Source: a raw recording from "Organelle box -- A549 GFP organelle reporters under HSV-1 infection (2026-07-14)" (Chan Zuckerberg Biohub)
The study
Live A549 human lung adenocarcinoma cells, each well carrying one GFP-tagged organelle marker, are left uninfected or given mCherry-tagged herpes simplex virus 1 (HSV-1) at MOI 3 and imaged every 3 h on a spinning-disk confocal.

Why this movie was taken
It is one of 32 virus-treated fields (wells C6, D6) for this marker, with 17 uninfected control fields (A6, B6); it was not chosen for what it shows. Well C6, virus added. Top left: GFP-tagged ATP1B3, a plasma membrane marker, as a maximum projection that may not span the cells' whole depth. Top right: label-free phase, one plane. Bottom left: the virus's mCherry, which fills infected cells, one plane. Bottom right: Hoechst (DNA), one plane. Six frames, at 0, 3, 6, 9, 12 and 15 h after virus addition; 0.351 µm per pixel. Contrast is fixed, with gamma 0.7 for fluorescence; the brightest parts can saturate. Bleaching, drift and focus are uncorrected. Cells can move, divide or detach unseen between frames.

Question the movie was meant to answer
Over 15 h after virus addition, do the ATP1B3 signal, cell shape, viral mCherry and nuclear DNA stain change, and if so when and in which cells?

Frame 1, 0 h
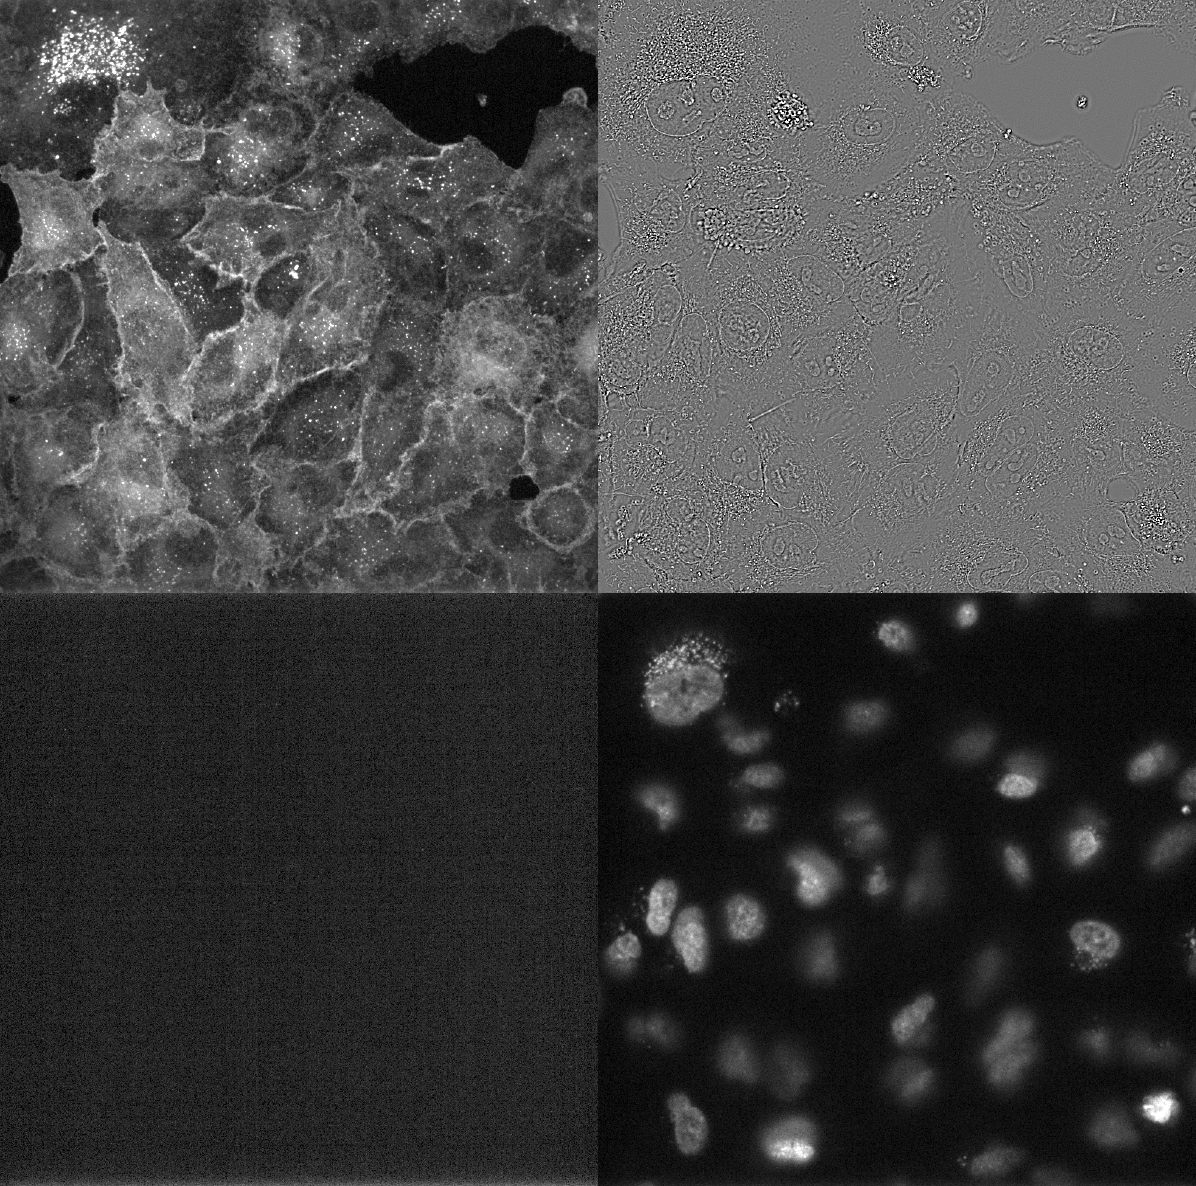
These A549 cells form a nearly confluent epithelial sheet, broken by one large cell-free gap and a few small ones, with no sign of infection. ATP1B3 is the β3 subunit of the Na,K-ATPase. From other work, β subunits act as chaperones that help the catalytic subunit leave the ER and reach the plasma membrane, where the pump maintains the ion gradients that control cell volume [PMC8192048]. Here the tagged protein traces ruffled edges and cell-cell contacts and covers the cell surfaces, with levels differing between neighbours. It also marks intracellular puncta, probably endosomes or lysosomes carrying recycled or degraded protein.

One very large cell at the upper edge has an oversized nucleus, probably polyploid, and a dense cluster of perinuclear granules that appear in both the GFP and Hoechst channels; these may be lysosomes with trapped dye or autofluorescence. Most other cells are spread flat, with oval nuclei and clear nucleoli in phase. Hoechst brightness varies partly because nuclei lie at different depths.

HSV-1 must fuse with a cell, deliver its DNA to the nucleus and express genes before mCherry accumulates. Its absence now fits virus just added, but cannot show which cells have taken up particles. The experiment asks whether viral takeover then alters pump-subunit distribution, adhesion and nuclear DNA organisation, and in which cells.

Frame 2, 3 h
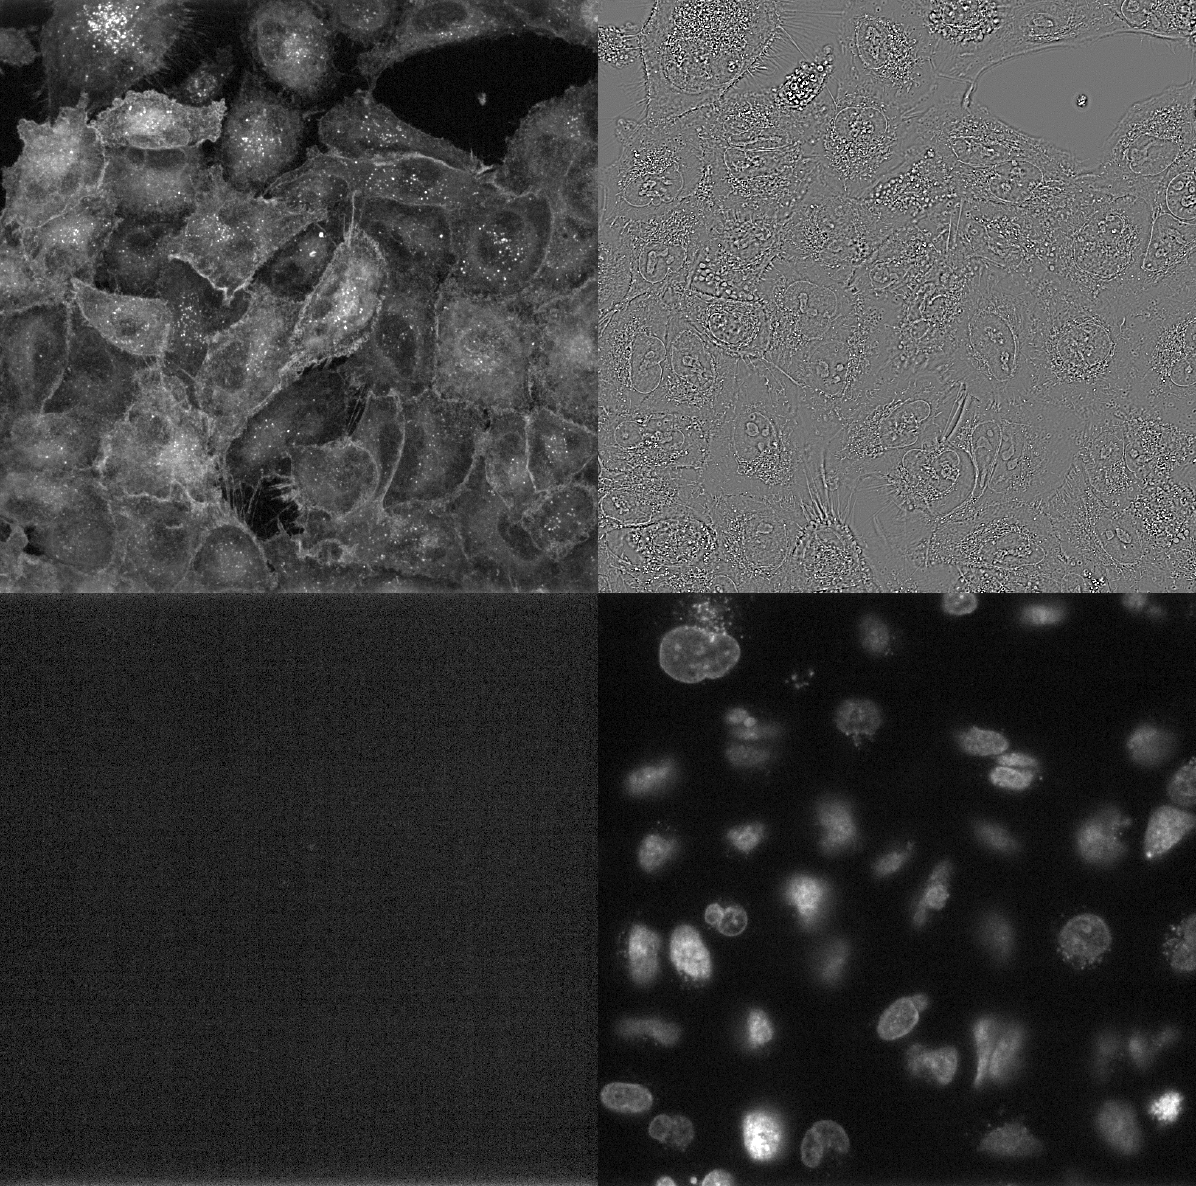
The A549 cells are remodelling their edges and rearranging within the sheet, with no viral reporter yet detectable. ATP1B3 outlines a new opening in the lower centre, spanned and fringed by thin membrane strands, probably retraction fibres left where cells pulled back but stayed anchored. Just above it, a cell is now compact and spindle-shaped with a thin trailing process, and the very large cell has drawn away from its neighbours, leaving a spiky free margin over new bare substrate. Small gaps at the left and lower right have closed as these opened, so total cell cover has not changed, at about 95% of the field. That fits ordinary motility at least as well as an early infection effect. Uninfected sheets close gaps over the same three hours, but another virus-added field also gained cover, so the difference is not yet telling.

ATP1B3 remains on surfaces, contacts and puncta, with no wholesale relocation. The giant nucleus now looks lobed, supporting polyploidy, but sharper rims and chromatin texture elsewhere may reflect focus. Absent mCherry does not exclude entry: viral genes may be active before the reporter accumulates.

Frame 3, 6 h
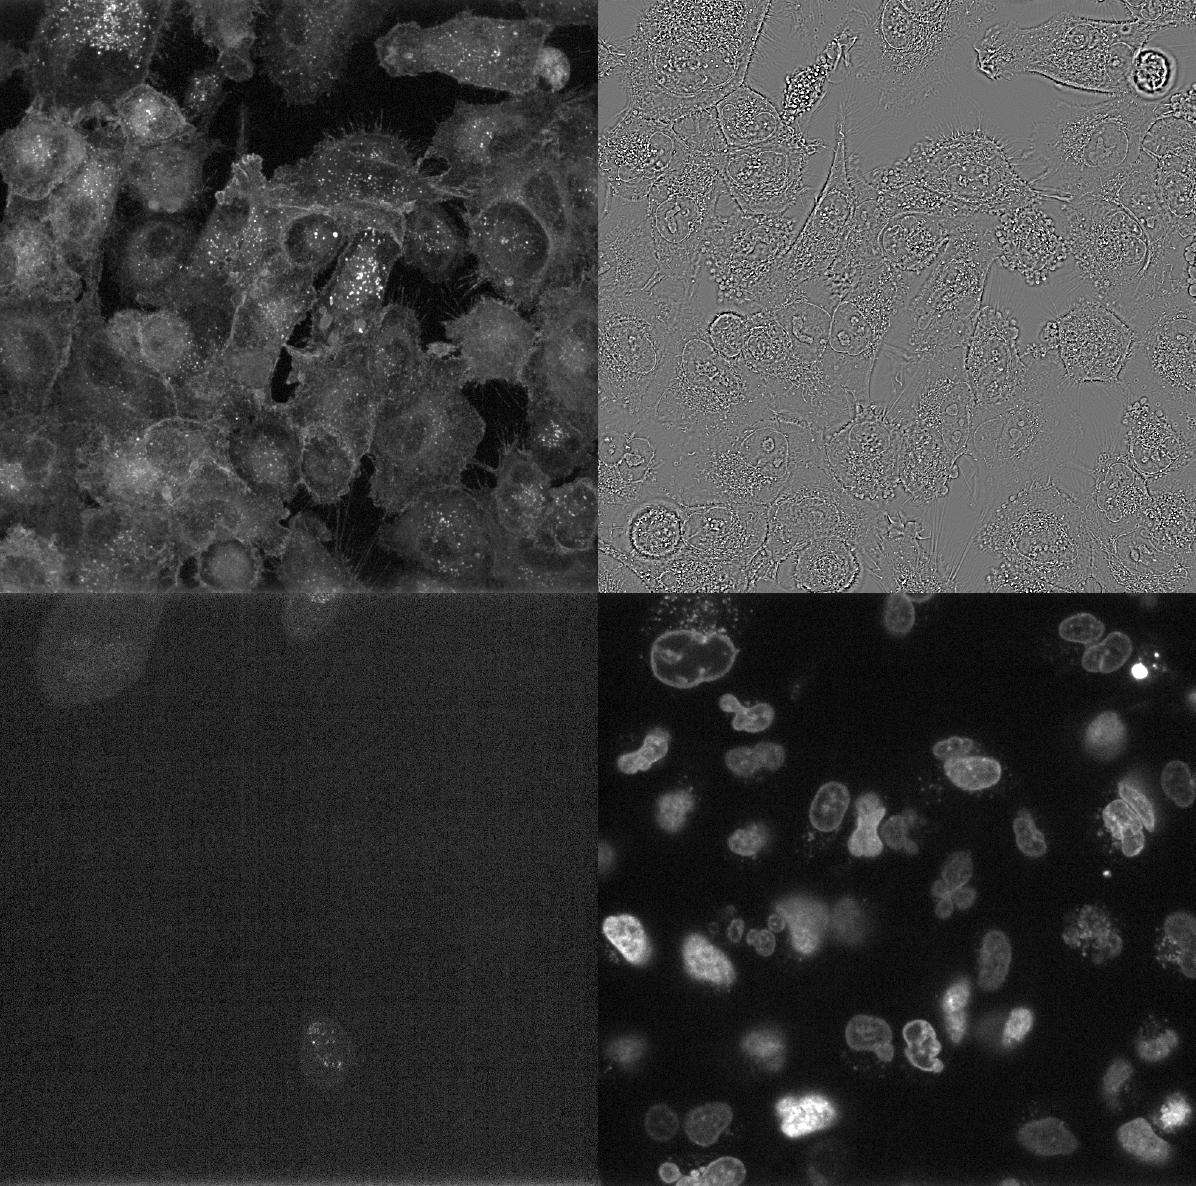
Viral gene expression is now detectable in a few cells while the sheet loosens across the field. mCherry faintly fills the very large cell, a cell at the upper edge and a compact cell in the lower centre; the last two also contain puncta, perhaps reporter clusters or autofluorescent granules. In the giant nucleus, DNA now lies mostly at the rim and in a few clumps around a darker interior. This fits chromatin being displaced by HSV-1 replication compartments, although focus has also shifted; the compact cell's nucleus is similarly rimmed.

Many reporter-negative cells have also pulled apart, leaving ATP1B3-marked retraction fibres, and several have knobbly, bleb-like margins. Uninfected sheets at 6 h are instead closing their gaps, so the loosening probably follows from virus addition, through infection still below detection or signals from neighbours. ATP1B3 has fallen about 40% since 0 h and is weaker along many contacts, against roughly 17 to 28% in uninfected cells imaged the same way. Bleaching therefore explains only part of the dimming, which includes reporter-negative cells. One central cell has coarse bright puncta, possibly from endocytosis. Near the upper right, a rounded cell with condensed, fragmented DNA is probably dying, without detectable mCherry.

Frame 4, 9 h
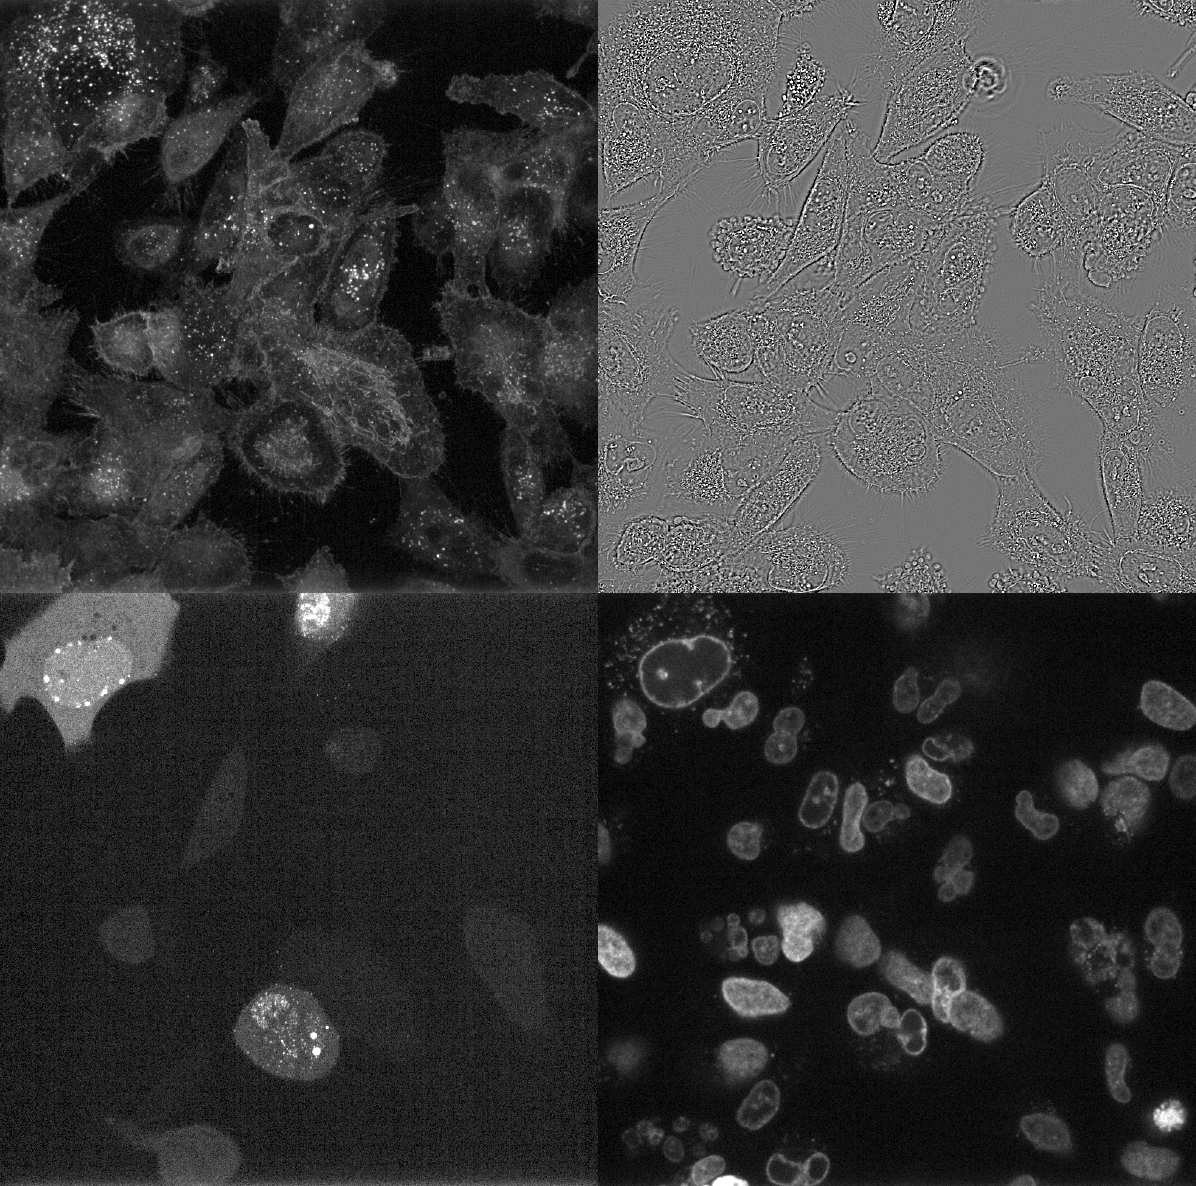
Viral gene expression is rising fast in the first responders and is now detectable in several more cells, and infected cells appear to be fusing with neighbours. At 6 h the compact lower-central cell was separated from the rounded cell beside it by an ATP1B3-marked border, and only it held mCherry. Now one outline encloses both nuclei, reporter fills the whole body, and its area has more than doubled. HSV-1 glycoproteins gB, gD and gH/gL are sufficient to fuse cells [PMC10892784]; engulfment or overlap is less likely but not excluded. mCherry also strongly fills the giant and upper-edge cells, with fainter signal in at least five others, including a spindle cell. This spread in timing could reflect unequal viral dose or cell state; onset can differ by more than 3 h even at higher dose [PMC5671993].

In the giant cell, mCherry is enriched in the nucleus, with bright foci along its rim. DNA there remains marginated around an emptied interior, strengthening the replication-compartment reading; two newly positive cells, near the upper centre and the lower edge, also have rimmed nuclei. What the foci contain is unknown.

The sheet has opened into wide gaps, with cells elongated or tethered by thin processes, including many without detectable reporter. ATP1B3 has lost more contact signal; the giant cell has many puncta, and a barely positive central cell shows a tubular network around its clustered nuclei, where separate nuclei stood at 6 h. This suggests pump subunit held in internal membranes, or surfaces folded together as cells merge.

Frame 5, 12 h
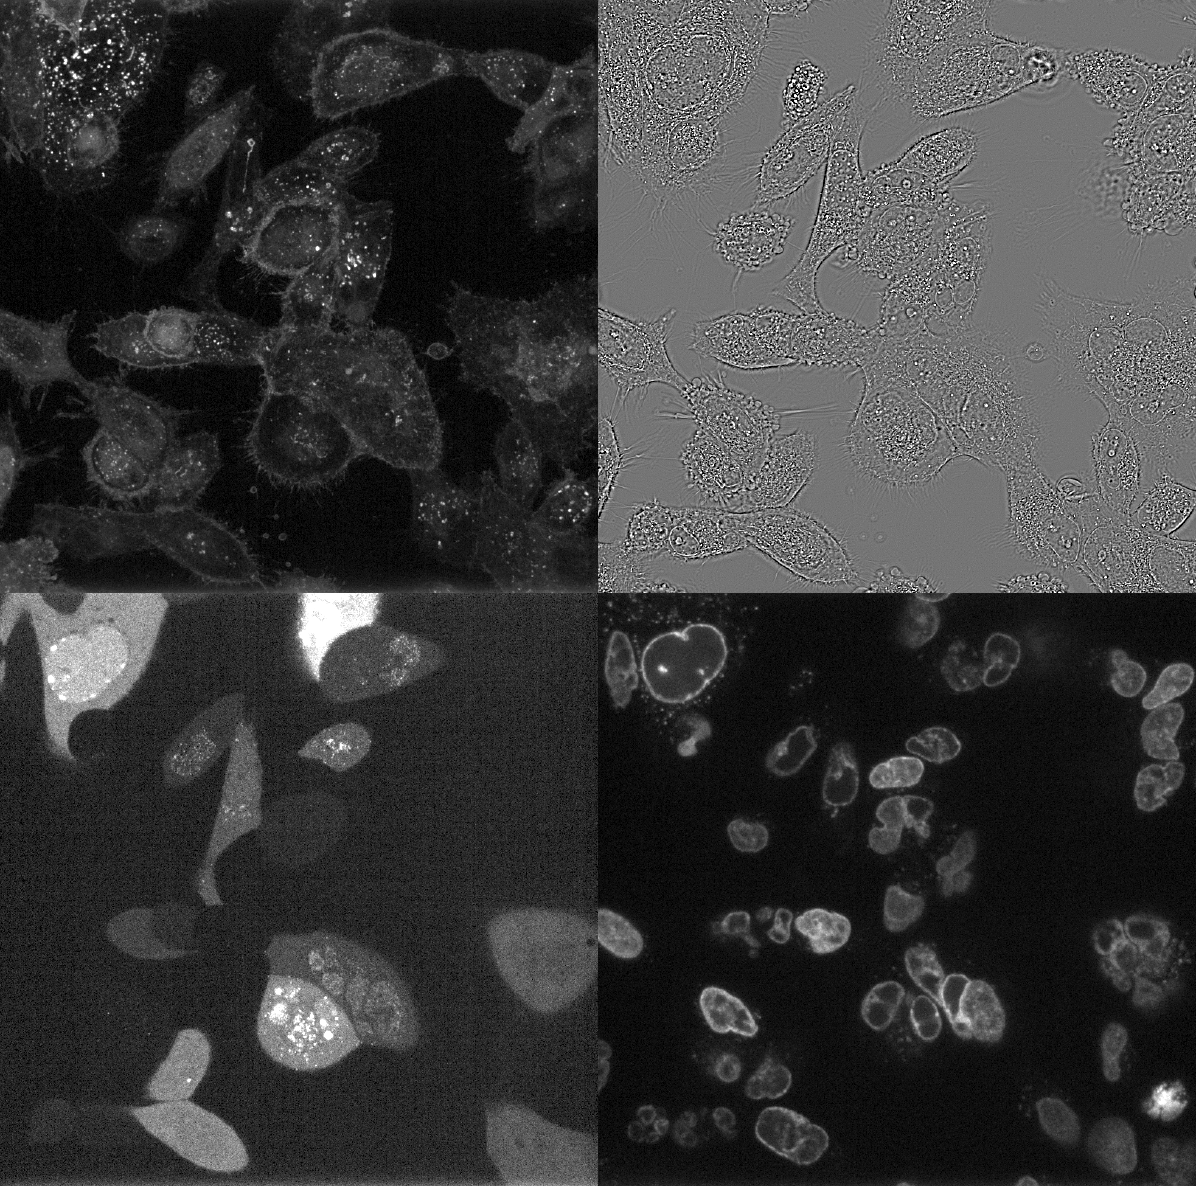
Infection has moved from a few early responders to a broad wave of viral gene expression, with mCherry now detectable in at least sixteen cells. The upper-edge cell, already near the display limit at 9 h, saturates further, and the spindle cell and the pair near the lower left have brightened sharply. Even at 12 h expression is asynchronous: secondary spread is possible, but slow starts from the original inoculum could give the same pattern.

In several positive cells, mCherry puncta coincide with nuclei whose DNA is rimmed and hollowed, and signal is enriched in many nuclei of the large central cell. This ties reporter foci to nuclear remodelling and argues against most being cytoplasmic autofluorescent granules, though some in the compact cell lie between its two nuclei. The two right-hand cells fill evenly, without foci. In the upper of these, the border with its neighbour seen at 9 h has gone and one continuous reporter-filled body now holds a cluster of nuclei, a second probable fusion.

The sheet is now islands with wider gaps, and blebbed cells without reporter persist. ATP1B3 still outlines several infected cells, while puncta crowd the giant cell, so surface loss is incomplete. The central cell's tubular network has gone, leaving puncta in one body with several nuclei. The tubules were therefore transient, whether they were internal membranes or folds between merging cells.

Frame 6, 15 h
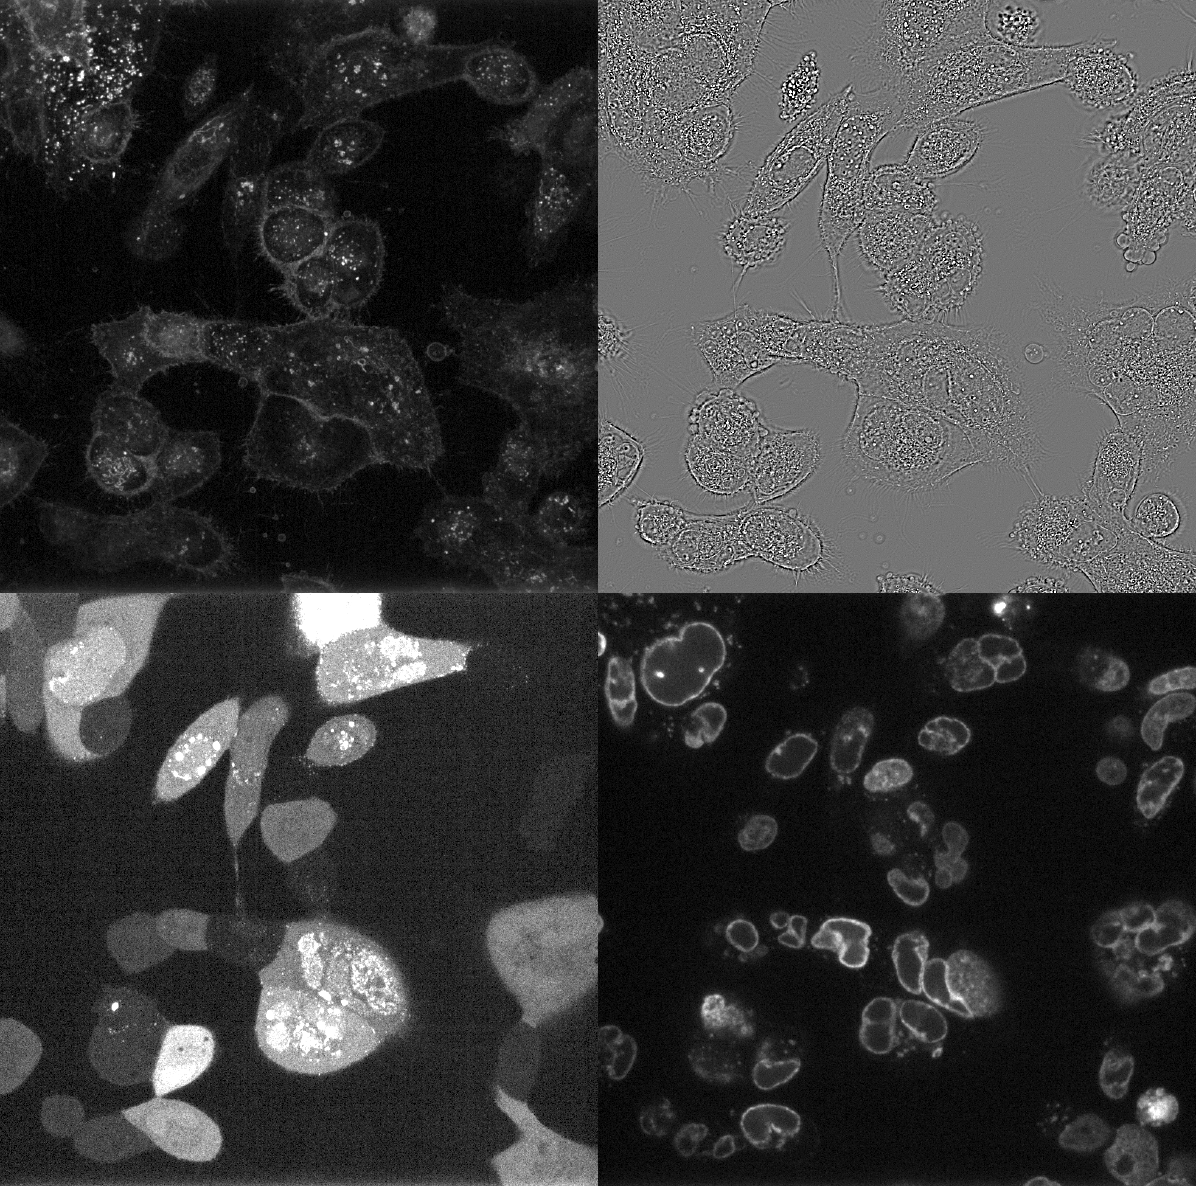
Viral gene expression is still recruiting cells while the giant cell, one of the earliest responders, levels off: mCherry now marks well over twenty cells, yet the giant nucleus is no brighter than at 12 h. The fastest risers are the cell beneath the saturated upper-edge cell, up about sixfold, and the oval cell beside the spindle cell; the large central cell brightens most in its nuclei. Fine nuclear puncta in the first two have become larger, brighter foci, fitting growth or merging of nuclear compartments.

Left of the central cell, a grainy nucleus has become rimmed and hollow although its cell is only faintly positive, so DNA remodelling can precede strong reporter signal. In the bright lower-left pair, the lower cell has a rimmed nucleus but no obvious foci, so foci are not required for it; the upper is also rimmed, but partial saturation could hide foci. In the blebbed cells beside them, a nucleus that was rimmed at 12 h is now dense and clumped, probably as its cell dies.

Cells in the upper-central cluster have rounded and blebbed, probably losing adhesion. ATP1B3 still outlines them, arguing against complete surface loss. Cells now cover only about 70% of the field and keep less than a third of the starting ATP1B3 signal. Uninfected sheets at this age are confluent and keep about three quarters, so virus addition, beyond bleaching, accounts for most of both changes, although thinner or rounded cells may contribute.

